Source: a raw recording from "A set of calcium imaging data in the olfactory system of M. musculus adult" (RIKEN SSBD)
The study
In vivo two-photon GCaMP imaging of the adult mouse olfactory system, from sensory neurons to mitral/tufted cells, comparing activity during nasal airflow and during odors at several dilutions.

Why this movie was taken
It is one trial of a concentration series that also has blank, guaiacol and acetophenone trials. The mouse is tracheotomized, with artificial sniffing at one cycle per 0.6 s (inferred). The signal is GCaMP3 in olfactory bulb mitral/tufted cells, probably their dendrites in glomeruli (inferred). Odor and dilution are read from the file label. Both panels show the same 497 x 24 µm strip, 0.66 µm per displayed pixel. Top: fluorescence in gray. Bottom: dF/F against the mean of 48-53 s (black no change; red, yellow, white increasing; blue, cyan decreasing), with 4 µm blur. The 208 frames, 0.106 s apart, each average 3 scans, so one sniff spans about 6 frames. They cover 48.0-69.8 s of a 73 s recording. Stimulus times are not recorded; onset near 55 s is inferred from other trials and odor offset is unknown. Motion, bleaching and detector offset are uncorrected.

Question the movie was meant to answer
Does mitral/tufted cell fluorescence change during guaiacol at 1:100, and if so where, when and in which direction?

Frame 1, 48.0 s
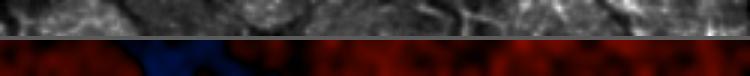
Mitral and tufted cells, the output neurons of the olfactory bulb, are being filmed through GCaMP3, which brightens as calcium enters during synaptic drive and spiking. The strip probably crosses several glomeruli: rounded patches of labelled neuropil, where apical dendrites branch, are parted by darker gaps that may hold unlabelled juxtaglomerular cells or vessels, and thin bright processes resemble dendrites. In the mouse, sensory neurons expressing the same odorant receptor converge on a glomerulus and release glutamate onto these dendrites, while periglomerular and other interneurons inhibit them. Each glomerulus can therefore be excited or suppressed by an odor. Airflow alone can also drive sensory neurons, partly through mechanosensitivity, so artificial sniffing may impose a rhythm before any odor arrives. The trial asks what guaiacol at 1:100 adds to that rhythm.

At 48.0 s, before the inferred odor onset, the cells are in their airflow-only state. Calcium signal sits slightly above its baseline mean across most of the strip but slightly below it in the dim territory between the two bright patches near one end. This difference between territories could reflect different sniff phases, slow spontaneous activity, or tissue movement; one frame cannot separate these, and none of it is an odor response.

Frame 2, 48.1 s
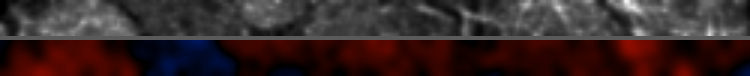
The mitral and tufted cells are still in their airflow-only state, and nothing here counts as a distinct event. Calcium signal edged up in both bright glomerulus-like patches and around the bright processes beside the dark gap, while it slipped back by 2–3 points toward the baseline mean in the mid-strip neuropil, the glomerulus beside the gap and the far end. The dim territory between the patches stayed about 4% below its mean, so that deficit is at least not single-frame noise.

One frame covers only about a sixth of the inferred sniff, so glomeruli at different phases of an airflow rhythm would diverge like this, some still rising as others begin to fall. GCaMP3 is not too slow for so small a fall: its half-decay after a spike burst was about 190 ms in cortical slices [PMC3465963]. Sideways tissue movement between the two frames is within measurement error, but photon noise or a small shift in depth remains possible. A sniff-driven rhythm would have to recur about every six frames in the same territories.

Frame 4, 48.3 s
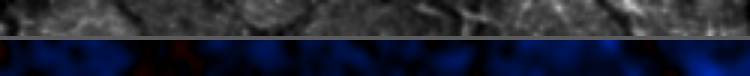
The mitral and tufted cells, still in airflow alone, pass from slightly above to slightly below their baseline mean across most of the strip. The fall is stepwise, with most territories near the mean at 48.2 s; the neuropil at the far end drops below it first and ends among the lowest. The dim territory beside the first bright patch does the opposite, recovering to about its mean.

This coherent, two-step decline of 10 or more points makes photon noise alone unlikely, and the opposite change in one territory argues against a purely uniform change in brightness. Glomeruli at different phases of an airflow rhythm could produce it, with dendritic calcium falling between inhalations; the speed is brisk for GCaMP3 but possible. Dendrites and glomerular borders stay almost in place, limiting sideways movement, though a small shift in depth cannot be seen directly. The mouse breathes through its trachea, so nasal airflow and lung movement are separately driven. Recurrence at the artificial sniff period would therefore favour an airflow-linked cause.

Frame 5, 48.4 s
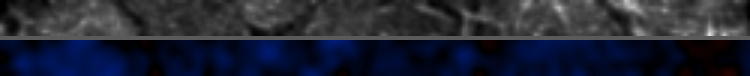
The mitral and tufted cells remain in their airflow-only state, and most of their neuropil stays 3–7% below the baseline mean, with the first bright glomerulus-like patch a little lower than before. The exception is the far end, where neuropil that had been among the lowest territories returns to about its mean within one frame, and the small bright processes at the strip's edge brighten with it.

The far end was also the first to fall, so it probably leads the others through the airflow cycle: its dendrites are already being driven again while the first patch is still reaching its trough. A fresh burst of sensory input could raise dendritic calcium this quickly. Sideways movement is too small to measure reliably here, although a slight shift in depth cannot be ruled out from one rebound. The dim territory has slipped back to about 3% below its mean, so it is again out of step with the far end.

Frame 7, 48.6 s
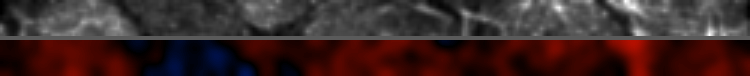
The mitral and tufted cells, still in airflow alone, swing from below to above their baseline mean across most glomerulus-like territories. Calcium signal rises first in the neuropil from mid-strip to the far end; the first bright patch only reaches its mean at 48.5 s, then climbs clearly by 48.6 s. The dim territory between the two bright patches stays mostly below its mean.

This largely repeats the 48.0 s pattern about one inferred sniff later, low territory included, which favours an airflow-linked rhythm. Inhaled air may excite sensory neurons feeding most of these glomeruli, with the first patch's dendrites responding later. The dim territory's cells may receive weak drive, follow another phase, or be inhibited by interneurons.

One recurrence cannot exclude movement locked to the airflow. The strongest rise follows a bright process beside a dark gap, where even a tiny shift could mimic calcium entry.

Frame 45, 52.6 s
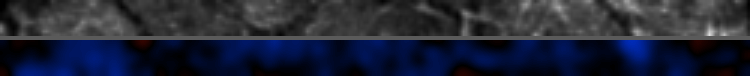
The mitral and tufted cells have kept to their airflow rhythm for four seconds, with no odor response. It recurs about every 0.6 s and swings most territories roughly 6–8% either side of their mean, so the change from mostly above to mostly below reflects sniff phase, not a lasting fall in activity. Over the latest cycle, calcium signal climbs from a widespread low at about 52.0 s, first from mid-strip to the far end. Both bright glomerulus-like patches are up by 52.2 s. The dim territory between them rises only at 52.3 s and stays raised at 52.4 s, when the far half has already fallen.

That order is stable from cycle to cycle: the far end leads, the first bright patch follows by about 75 ms, and the dim territory lags further with about a third of the patches' swing. Its cells therefore seem both late and weakly driven. Different sensory input timing or local inhibition could set the lags.

Sideways movement locked to the sniff is under 0.1 µm, too little to create these phases across whole glomeruli, though depth movement is not measured. The bright process beside the dark gap peaks lower than at 48.6 s, perhaps through drift or bleaching.

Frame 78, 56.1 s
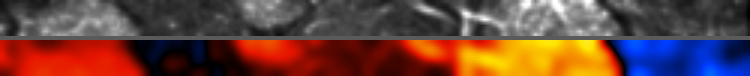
Mitral and tufted cells have moved from airflow rhythm into a glomerulus-specific state, most likely the guaiacol response, with excitation and suppression side by side. The glomerulus just before the oblique dark gap leads, jumping to about 40% above baseline at 55.2 s and about 90% on the next sniff, at 55.8 s. The two bright patches join later and reach about 50%; the fine processes rise with them, and mid-strip neuropil is only starting to build. By 56.1 s all are in a sniff trough, but the strongest stays far above earlier swings, as expected if each inhalation adds calcium to a sustained rise. The processes beside the strongest glomerulus fade later than its core, perhaps because they are driven later or clear calcium more slowly.

Beyond the gap, the far-end cells fall from 55.2 s and stay 10–20% below baseline throughout the cycle. Interglomerular inhibition could do this, but so could guaiacol reducing activity in their own sensory neurons; odor-evoked inhibition has been detected in sensory neurons themselves [PMC7335155]. The dim territory stays near its mean and loses its rhythm. The companion blank trial shows a smaller change at this time, with the patches falling and the far end rising, so airflow switching alone cannot explain these opposite responses. The sharp reversal across a stationary border also argues against movement as the main cause.

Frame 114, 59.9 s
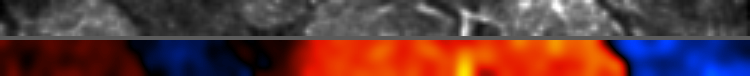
Over these four seconds the glomeruli have adapted at very different rates to what is probably continuing guaiacol. The mitral and tufted cells of the two bright patches fall from a sniff average about 40% above baseline to near zero, and now only swing around it. The strongest glomerulus eases from nearly 80% to about 30%, yet still rises with every sniff, dipping at 59.6–59.7 s and recovering by 59.9 s. Mid-strip neuropil hardly adapts: it reaches about 40% by 56.3 s and repeats that peak on every later sniff, with troughs near 13%. Its apparent spread since 56.1 s mostly reflects sniff phase, since that moment was a trough and 59.9 s is a peak. Its sharp edge beside the second patch suggests a separate glomerulus.

At guaiacol 1:300 and 1:900 the same patches hold about 30% at this time, so their fading here depends on concentration. Strong odor probably adapts sensitive sensory neurons; peripheral adaptation accounted for habituation in other mouse glomeruli [PMC4585128]. Presynaptic inhibition could add to it. The far-end cells remain about 20% below baseline although the strongest glomerulus has lost over half its excitation, which argues against inhibition scaled to that neighbour.

The upright process peaks near 92% at about 57 s and is still near 55%, the highest in the strip, with clear sniff swings. It probably receives continuing drive as well as clearing calcium slowly.

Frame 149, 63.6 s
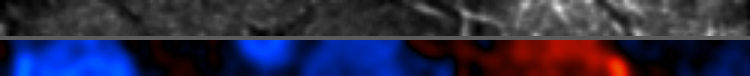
The guaiacol response has ended abruptly, and the mitral and tufted cells have entered an after-response state. Mid-strip neuropil, still peaking near 40% at 60.6 s, fails to rise after 61.2 s and is 10% below baseline by 61.9 s; the upright process falls from about 45% to baseline by 62.0 s. The far-end cells escape suppression even faster, from about 20% below baseline at 61.5 s to their mean at 61.8 s. The blank trial also switches back near this time, so odor flow probably stopped at about 61.4 s.

Both bright patches sink to 27–30% below baseline and lose nearly all sniff modulation, while mid-strip settles near 15% below. Adapted sensory neurons, presynaptic inhibition or lingering postsynaptic inhibition could blunt their airflow drive. The strongest glomerulus keeps a clear rhythm between its mean and nearly 20%, so its sensory input persists. That contrast, and the dim territory near its mean, argue against uniform bleaching and against movement as the source of the rhythm.

The far-end cells now swing between near baseline and about 10% below. Their release while the strongest glomerulus is still raised fits loss of odor action on their own sensory neurons at least as well as loss of lateral inhibition.

A thin, process-like rim of the strongest glomerulus beside the gap brightened during the response and remains about 26% raised. Slow calcium clearance or a local tissue shift could explain it; tissue across the gap has not moved sideways measurably.

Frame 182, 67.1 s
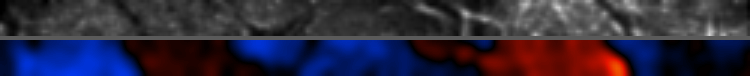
The mitral and tufted cells of both bright patches are regaining their airflow rhythm. At 63.6 s they lay flat nearly 30% below baseline; now each sniff lifts the first patch from troughs of 25–29% to peaks near 13% below, clearest at 66.5–66.6 s, and the second follows. Troughs have scarcely recovered, so airflow drive returns before the resting level does. The patches peak about 100 ms after the strongest glomerulus, about twice their lag before odor, as if recovering sensory neurons or lingering inhibition delay them. Mid-strip neuropil stays 10–16% below baseline with a smaller rhythm.

This recovery argues against steady bleaching or depth drift. So do companion trials: the blank has no such late patch deficit, whereas after acetophenone the deficit falls on mid-strip neuropil, which that odor excited, and spares these patches. The after-effect therefore seems to follow prior excitation.

The strongest glomerulus still follows the sniff, falling to about its mean at 66.7–66.9 s and rising again by 67.1 s. The dim territory is slightly raised throughout and highest at 66.7 s, near its neighbour's trough, which supports late-phase input, perhaps with modest disinhibition.

The far-end cells still move between near baseline and about 14% below, so their recovery has stalled. The thin rim beside the gap remains raised by 17–30% with a sniff rhythm; similar rims persist in the weaker guaiacol trials. Slowly clearing calcium and odor-evoked tissue change both remain possible.

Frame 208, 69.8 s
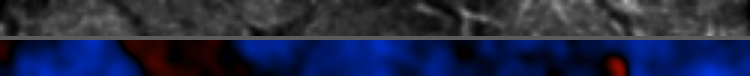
The last guaiacol-related excitation has faded from the strongest glomerulus, leaving its mitral and tufted cells in a weakened airflow rhythm. They sit slightly below baseline at 69.2 s, peak near 8% at 69.5 s, below the 67.1 s level, then sink below baseline again by 69.8 s. Their troughs had previously stayed near the mean, so both sustained drive and peak have probably declined, though drift or bleaching could contribute.

The first bright patch continues to recover: it is lowest at 69.3–69.4 s, about 20% below baseline, and within about 6% of it by 69.6 s, just after the strongest glomerulus peaks. Its sniff swing is now close to its size before odor, so sensory drive has largely returned, but its average stays below baseline. The second patch recovers in the same way, while mid-strip neuropil remains about 10% below.

The dim territory stays raised, strongest around 69.1–69.2 s as the strongest glomerulus falls; this again fits late-phase input and argues against uniform bleaching. The far-end cells keep their partial rhythm. The thin rim beside the gap is fading too, from about 24% to 9–18% above baseline, and still follows the sniff. Its decline alongside the strongest glomerulus is compatible with slow calcium clearance, without excluding a slowly reversing tissue shift.

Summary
Olfactory sensory neurons excite mitral and tufted cell dendrites within glomeruli, while interneurons can inhibit them; GCaMP3 reports the resulting calcium. From 48.0 to about 55 s, airflow alone drove a regular 0.6 s rhythm of about 6–8% in most territories. The far end led, the bright patches followed, and the dim territory came last and weakest.

At about 55.1 s, calcium rose sharply in the strongest glomerulus, reaching about 90% above baseline. The two bright patches followed to about 50%, mid-strip neuropil reached about 40% by 56.3 s, and the far-end cells fell to about 20% below baseline. The upright process climbed until about 57 s, declined with sniff-sized ripples, then reached baseline by about 62 s.

The patches adapted to near baseline by 59.9 s and the strongest glomerulus to about 30%, while mid-strip kept the same sniff peaks until 61.2 s. The response collapsed at 61.2–62.0 s and the far end was released. Both patches then lay nearly 30% below baseline with almost no rhythm, which returned from about 65–66 s; the strongest glomerulus faded to a weak rhythm.

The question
Yes: fluorescence changes strongly and in both directions, from about 55.1 s to 61.5 s. It rises in the strongest glomerulus, both bright patches, mid-strip neuropil and nearby processes. It falls in the far-end cells, while the dim territory barely changes. Afterwards the patches and mid-strip neuropil fall below baseline.

Guaiacol is the likely cause. The companion blank shows a smaller change over the same period, but in the opposite direction: patches about 14% down, far end about 6% up. So switching the airstream has an effect of its own, yet cannot produce this response. Guaiacol at 1:300 and 1:900 excites the same glomeruli, later and more steadily; acetophenone instead suppresses the patches. The late deficits are absent from the blank, so bleaching alone does not explain them. Stimulus times remain inferred, and only one trial of each condition was compared.

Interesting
1. Adaptation is glomerulus-specific and depends on concentration. The bright patches fade within about four seconds at 1:100 but hold at 1:300 and 1:900, while mid-strip does not fade. Sensitive receptors driven hardest may adapt first, as in other work on peripheral habituation [PMC4585128]; presynaptic inhibition could contribute. The sequence is clear, the cause unknown. Image sensory terminals alongside mitral/tufted dendrites.

2. Far-end cells are suppressed by a nearly constant amount while the strongest glomerulus loses over half its excitation. Inhibition scaled to that neighbour is therefore unlikely, and strong lateral inhibition from any one glomerulus is scarce in mouse bulb [PMC6367436]. Guaiacol may instead reduce activity in their sensory neurons, though distributed inhibition remains possible. Test with terminal imaging and local GABA-receptor block.

3. After odor, the patches lose their airflow rhythm for about four seconds, then regain it with a longer lag. After acetophenone the deficit shifts to mid-strip neuropil, which that odor excited, and the patches recover promptly. Airflow drive thus seems to be silenced where odor had excited most, probably by receptor adaptation, although the strongest glomerulus keeps its rhythm. Test by imaging sensory terminals during recovery, with a calcium-insensitive reference label.

